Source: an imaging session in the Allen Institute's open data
# A slow glow in motor cortex ran a brain–computer interface, and then jammed it

A mouse was asked to earn water with one small patch of its motor cortex. The patch grew 35% brighter during the session, 90% of trials succeeded, and success continued while the task was made eleven times less sensitive. That sounds like a neuron being trained.

Yet the patch rarely produced the brief bursts on which the task is meant to run. It brightened and faded over minutes, as did patches with no influence on reward. When it settled at a high level, the mouse spent two-thirds of its time waiting for the next trial. The clearest signal tied to behaviour was a dimming: more than half of the recorded sites darkened for a second or two after the mouse began to drink, in a pattern that also appeared at rest and may be the shadow of widening blood vessels.

## The circuit and the task

Layer 2/3 of motor cortex is a recurrent network whose neurons become active before and during movements. An optical brain–computer interface ties reward to the fluorescence of one of them, so the animal must find a way to drive that cell. In published work with this task, mice improve within tens of trials, the conditioned neuron gains more activity than its neighbours, and its brief bursts deliver most of the spout's travel in the last second before reward (Daie and colleagues, bioRxiv, 2026).

Here a water-restricted female mouse, nearly six months old, was imaged with a two-photon microscope 150 µm deep in primary motor cortex. Twenty hand-picked patches of equal size were followed at 58 frames per second, for three minutes of rest and, about 40 minutes later, for 38 minutes of the task. They were presumably placed on cells. I call them sites, because each also collects light from surrounding tissue and no image is available to confirm its contents. The mouse carried the gene-editing enzyme Cas9, but the records name no edited gene, fluorescent indicator, cell type or day of training.

Each trial began with a tone. Whenever the conditioned site was brighter than a fixed threshold, a spout moved towards the mouth, faster for a brighter signal. It had ten seconds to cover 7 mm, and a lick then released water. After a success, the next trial could not start until the signal had been low for a fifth of a second. The experimenter reduced the sensitivity in steps, which slowed the spout but also relaxed what counted as low. The signal sent to the spout confirms which site was in control.

The spout arrived on 145 of 161 trials and the mouse drank on 132, often starting to lick about half a millimetre before the spout stopped. Its appetite faded steadily, from 18 licks per reward in the first third of rewards to 9 in the last. It collected 129 of the first 130 arrivals and only 3 of the final 15.

## What this session shows

### 1. Sites drifted upward together, but waxed and waned on their own

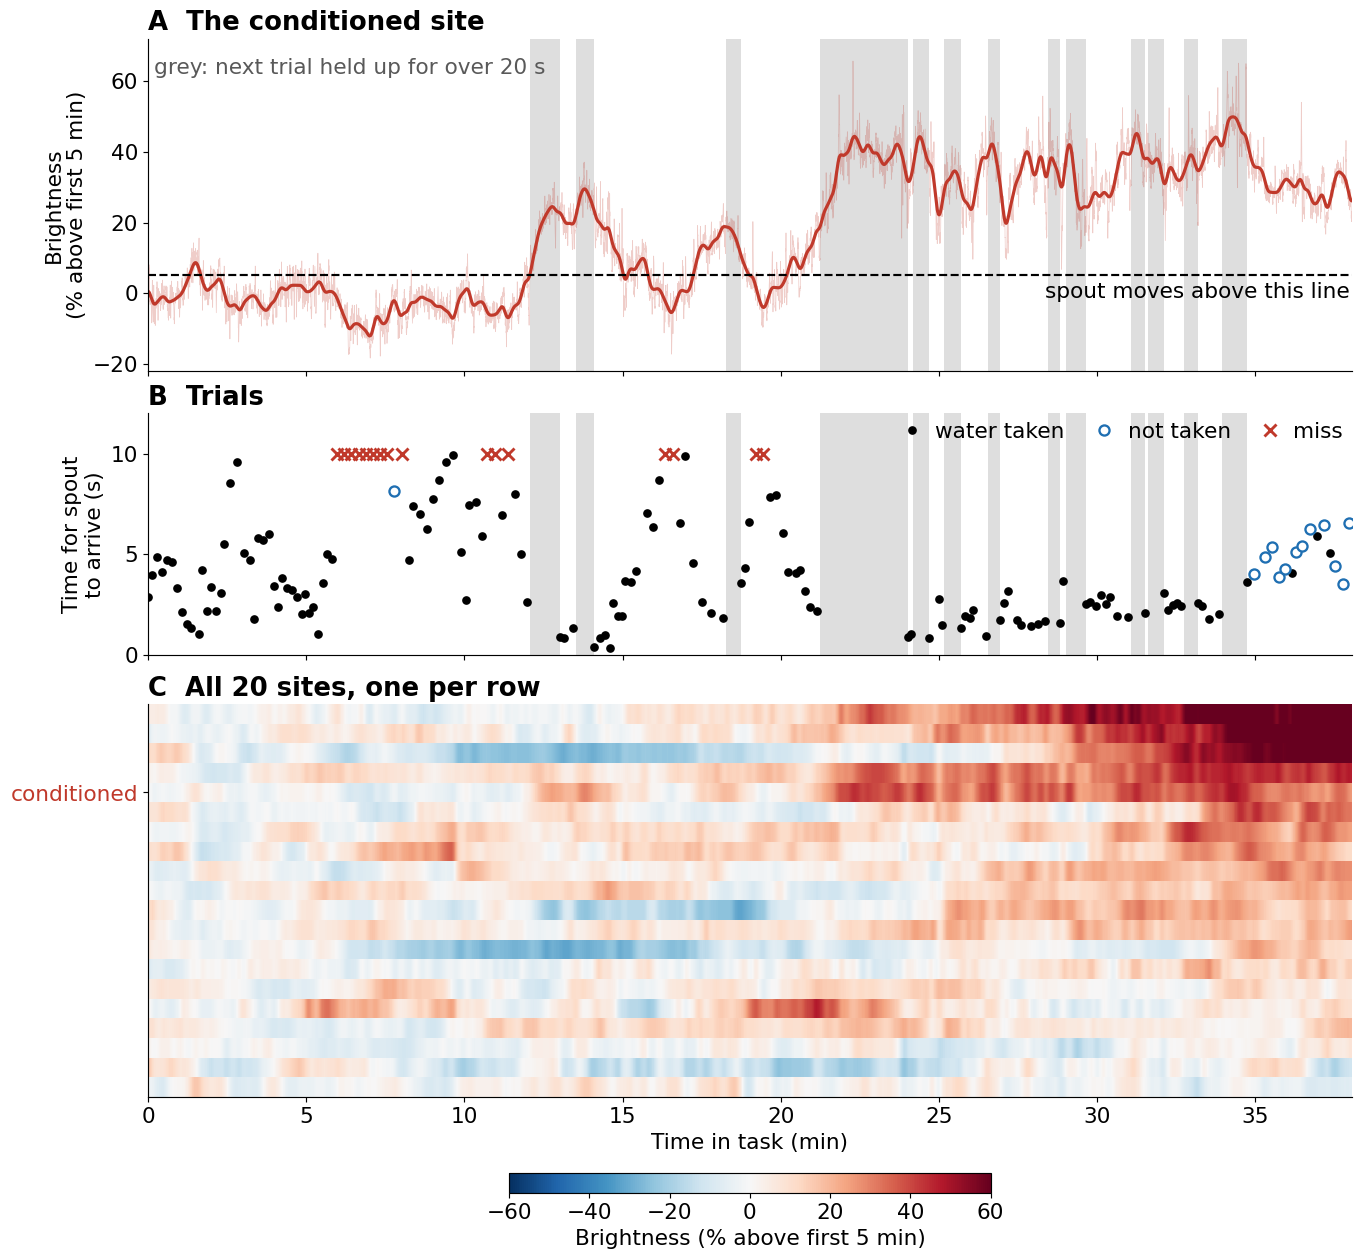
In a typical site, changes lasting about a minute or longer made up 78% of the variation in second-by-second brightness. This slow level ranged over 31% of the site's mean, and over 17% to 84% across sites. Between the first and last five minutes the median site brightened by 19%. The conditioned site's gain of 35% ranked only fifth. Three sites with no influence on reward gained 65% to 72% (panel C).

The session-long trend made up over half of the slow variation. With it set aside, the sites went their own ways: the median correlation between their slow levels fell from 0.29 to 0.01. The conditioned site made two large climbs, near minutes 12 and 21, each of 28% in 70 seconds (panel A), while the median of the other sites moved by only 1% and 2%. Such climbs were ordinary, since a typical site's steepest was 26%. Slow wandering was present before the task too: a typical site ranged over 12% in three minutes of rest, against 15% in equally long stretches of the task.

Bleaching would dim the sites, and a change of laser power should move them together. A drifting focal plane is harder to dismiss, since it can brighten one cell while dimming the next. Several sites did step at once near minute 10, when the estimated depth changed. The field also shifted sideways near minutes 22 and 24, though by less than 2 µm during the climbs themselves. Tissue position accounted for about a quarter of the variation around the trend, twice the chance level, but the depth estimate was poor. My best guess is that focus drift supplies the common trend, while something local, such as the sustained calcium level of individual cells, supplies the separate waves.

### 2. The slow level and imaging noise were enough to move the spout

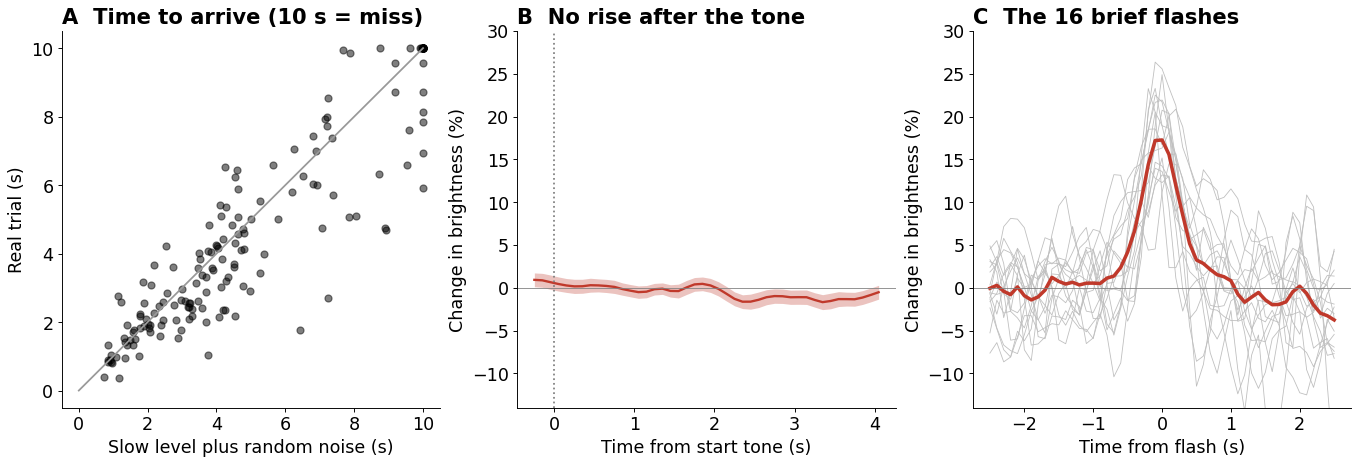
The threshold lay just 5% above the conditioned site's starting brightness, while single frames flickered by about 11%, as expected when few photons are collected. A third of early frames therefore crossed the threshold. Upward flickers advanced the spout and downward flickers could not pull it back, so noise worked as a ratchet. The slow level set how quickly the ratchet turned.

An artificial signal made only of the site's slow level and random noise, passed through the task's rules, succeeded on about 145 trials, close to the real count. Its arrival times correlated with the real ones at 0.90 (panel A). Without the noise it won none of the first 37 trials, and with the noise it won them all. Even the site's resting trace would have won every trial at the opening setting. Late success depended on the slow climb: had the site kept its starting level, almost none of the last 50 trials would have succeeded. All 16 real misses came with the slow level below threshold and the sensitivity already reduced.

The site did not answer the tone (panel B). In the following second and a half it differed from its surrounding level by 0.0%, with a standard error of 0.25%. That alone says little, because in the published task conditioned neurons are chosen for weak tone responses and gain their activity late in the trial. But no late burst developed either. The final second of a trial supplied 33% of the spout's travel, close to the 30% expected from a steady creep, and brightness in that second stayed about 1% above the surrounding level from early trials to late.

Faster signals did add a little. The first 37 real trials took a median of 3.3 seconds, against 4.3 for the artificial signal. Across the session, the real trace also reached the goal about 0.2 seconds sooner from the true start times than from random nearby ones. That small edge could be weak control by the mouse. It could also arise because random starts sometimes catch the dimming that follows a drink.

### 3. Staying bright won every trial but held up the next

A trained neuron in this task has to switch off as well as on. After minute 21 the conditioned site stayed high, and from minute 25 onwards it was above threshold on 97% of frames. Trials, once started, were won quickly, but they were slow to start. The typical wait had been 1.2 seconds early in the session. The second climb produced a wait of 166 seconds, which ended only as the field lurched by about 50 µm. After minute 21 waiting filled 66% of the time, compared with 17% in the first twelve minutes. Across trials, a brighter slow level meant a longer wait (rank correlation 0.68).

The site almost never switched off. Of the 39 trials between minutes 21 and 34, only three followed a real dip of the required length. Nearly all the rest began because the signal sent to the spout froze briefly on one dim frame.

The waits cancelled the benefit of winning. The mouse earned 6.5 rewards per minute in the first six minutes, at the most sensitive settings, but only 3.3 over the next fifteen, which held all the misses. Between minutes 21 and 34, with no misses and every drop collected, it earned 3.0.

A sustained rise in firing could in principle be a crude learned strategy. But a rise that brings no more water, persists when the mouse mostly ignores the spout and is exceeded by four unconditioned sites is weak evidence of learning. More probably the slow level was outside the animal's moment-to-moment control.

### 4. The conditioned site had rare flashes, often near the start of licking

The site was not inert. About sixteen times in 38 minutes it flashed by about 17% for roughly 0.6 seconds, while the other sites on average stayed flat (panel C above). It had only a few dips of comparable size, and more flashes than any other site, although two others had about ten. These events are the best evidence here for bursts of firing in a neuron, but their average shape is nearly symmetrical and lacks the long tail of a typical calcium transient.

The flashes did not clearly multiply with practice: eight fell in each half of the session. Nine came within about a second of the start of a licking bout, where chance predicts three. Some of this is built in, because a flash pushes the spout into reach. However, three of the eight flashes between trials, when the signal could not move the spout, also accompanied licking, against about one expected.

On ordinary trials the site brightened by about 2% just before the first lick. This looks like motor preparation, but the task selects such moments, since the spout tends to arrive on an upswing. The rise before arrival was 1.2% for true trial starts and 1.1% for imaginary ones. Around 31 onsets of licking outside trials, the site rose by 1.2% just before and 2.2% in the following second, with standard errors near 0.7%. A weak link to mouth movement is therefore plausible.

### 5. The fast response to reward was mostly the brain moving

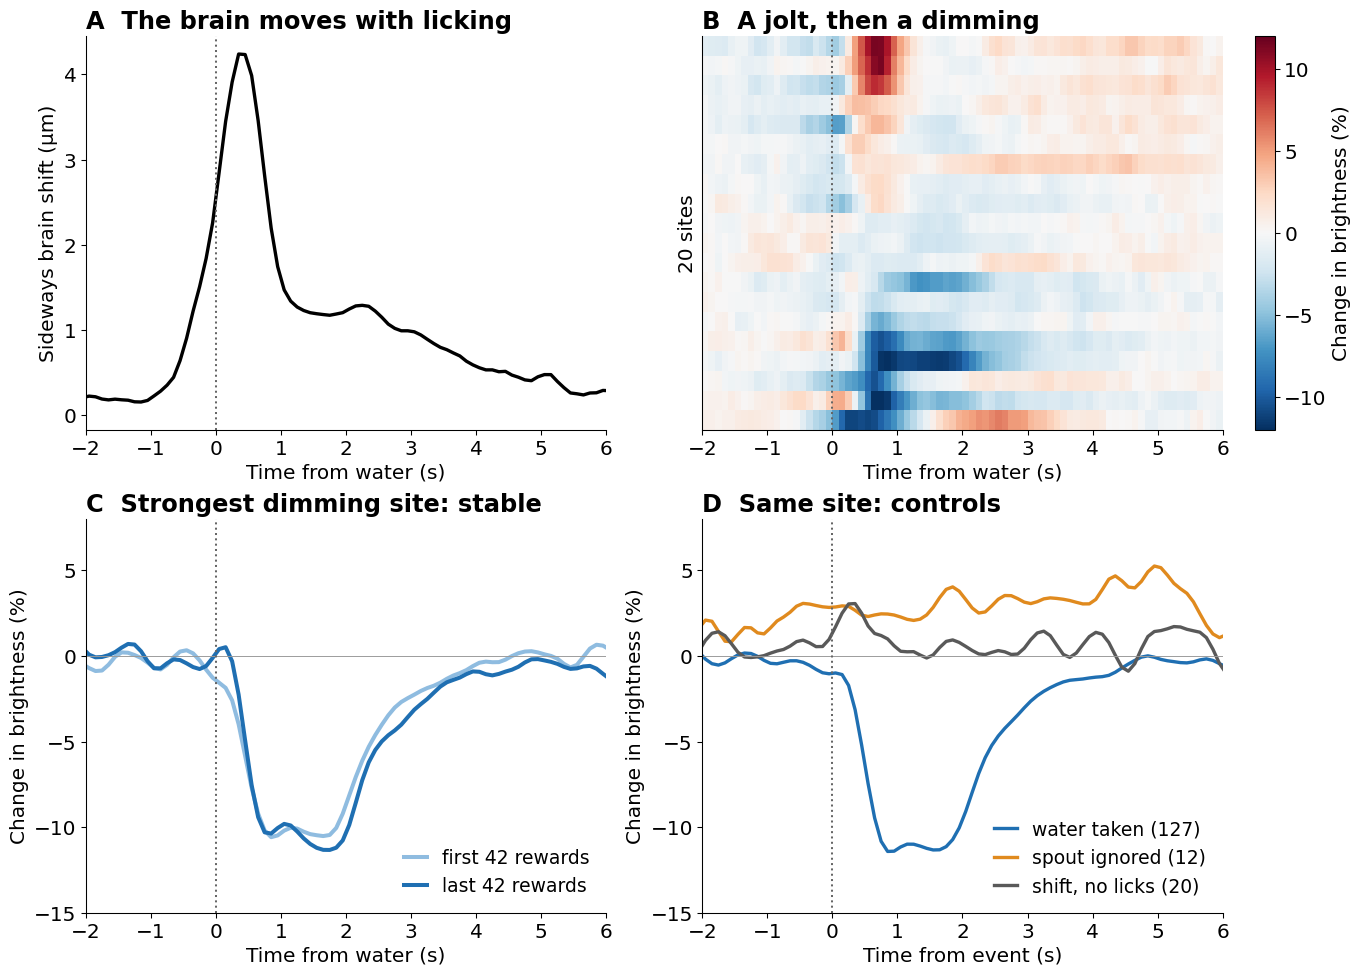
As the mouse began to drink, the cortex slid sideways by about 4 µm. The tracked shift peaked roughly 0.4 seconds after the water and had mostly returned by one second (panel A). During this jolt eight sites brightened and eight dimmed beyond chance, by up to about 10% (panel B). Each site kept its preference: the pattern across sites correlated at 0.90 between the first and last thirds of the rewards.

This resembles a stable population of reward-excited and reward-inhibited neurons. However, 20 similar shifts with no licking or water produced almost the same pattern (correlation 0.88). Measured motion predicted a median of 26% of the sites' fast fluctuations, and 65% at the most affected site. Once its contribution was allowed for, only one of the eight brightenings remained.

The likely mechanism is mechanical. Movements of the jaw and body displace the brain. The microscope moves each patch to follow it, but only three times a second, so patches slip off their targets and are put back late. Brightness jumped within a single frame when the patches were moved, in the same pattern as after water (correlation 0.89). The same movement gives the same error each time, which would explain why these apparent preferences were so stable.

### 6. A slower dimming followed drinking, and also appeared at rest

Between 1.2 and 2.2 seconds after the water, 12 of the 20 sites were dimmer than chance allows and none was clearly brighter. Nine still dimmed after allowing for measured motion. The strongest lost 11% of its light and dipped on 94% of rewards. Three others lost 5% to 7%, and the remaining eight, including the conditioned site, only about 2%.

This dimming behaved differently from the jolt. At the strongest site it was absent after brain shifts without licking, and absent when the spout arrived but was ignored, mostly at the session's end (panel D). It appeared at about half strength after licking bouts that brought no water. It also kept its own time. Licking after a reward shortened from 2.5 to 1.2 seconds over the session, yet the dip kept the same depth and stayed beyond half that depth from about 0.5 to 2.3 seconds (panel C). The pattern across sites was fairly stable from early to late (correlation 0.74), although one site's dip deepened from 4% to nearly 10%.

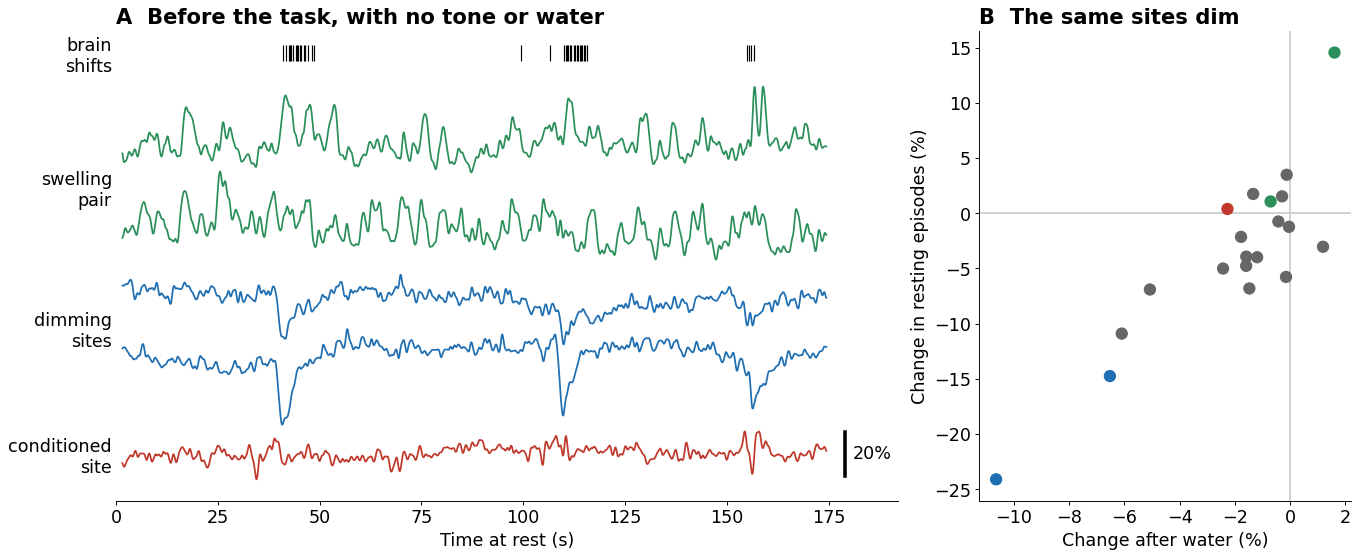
Water was not required. Three times during rest, the same strongest site lost 26% to 30% of its light for three to four seconds (panel A). Each episode came with small brain shifts that suggest fidgeting, although twice the dimming led the main cluster of shifts by a second or more. Across all 20 sites, these episodes matched the pattern after drinking with a correlation of 0.86 (panel B), or 0.67 without the two strongest dimmers.

Other work shows that fidgets and brief movements dilate cortical arteries (Zhang and colleagues, Neurophotonics, 2022). Blood absorbs light, and such vascular changes alter the two-photon brightness of neurons even when they carry a label that cannot sense activity (Yogesh and colleagues, eLife, 2025). A dilation accompanying movement would explain a dimming that keeps its own time and always favours the same sites, presumably those beneath a vessel. It is my preferred reading, but no vessel was measured, and the onset is fast for a purely vascular event. Inhibition of continuously firing neurons during movement, or a slow displacement in depth, could give a similar result.

### 7. Two sites shared a restless, seconds-long swell

Two sites stood apart from the other eighteen (green in the last figure). At rest they repeatedly swelled in brightness by about 20%, for a little over two seconds, typically every nine seconds. The intervals were irregular, with no sharp rhythm. The swells continued during the task at similar size and slightly shorter intervals.

The two often rose together, with a correlation of 0.44 at rest and 0.47 in the task, compared with about 0.1 for a typical pair. Their link survived allowing for everything they shared with the other sites (0.40 and 0.50), so motion or a background glow common to the whole field is an unlikely cause. Nor were they copies of one signal. One brightened by 15% in the resting episodes that dimmed other sites. After water it dipped by 10% during the jolt, then rose 5% above its usual level. Its partner hardly changed at either time.

These may be two continuously active neurons following a common input that waxes and wanes with the animal's state. They could instead lie beside the same vessel, whose diameter can fluctuate on a similar timescale. Their positions are not available, so whether their similarity reflects closeness cannot be tested.

## What remains a guess

The measurements establish, for one mouse on one day, that a slow change in one site's fluorescence largely governed the interface, and that the more obvious reward responses came with movement. They do not establish why brief neuronal events were so scarce at these twenty sites.

One possibility is a bright, weakly responsive label, or a detector channel dominated by a static marker, which would leave motion and blood as the largest fast signals. Another is unhealthy cells. In injured neonatal brain slices, neurons overloaded with calcium stay bright and drop out of network activity (Suryavanshi and colleagues, eNeuro, 2024), although that preparation is far from an awake adult cortex. A third is that these cells really do hold sustained states of activity for minutes. Nothing here supports attributing the result to gene editing, or concluding that this mouse's cortex was unable to learn. With most trials won at little effort, the circuit may have had little reason to change.

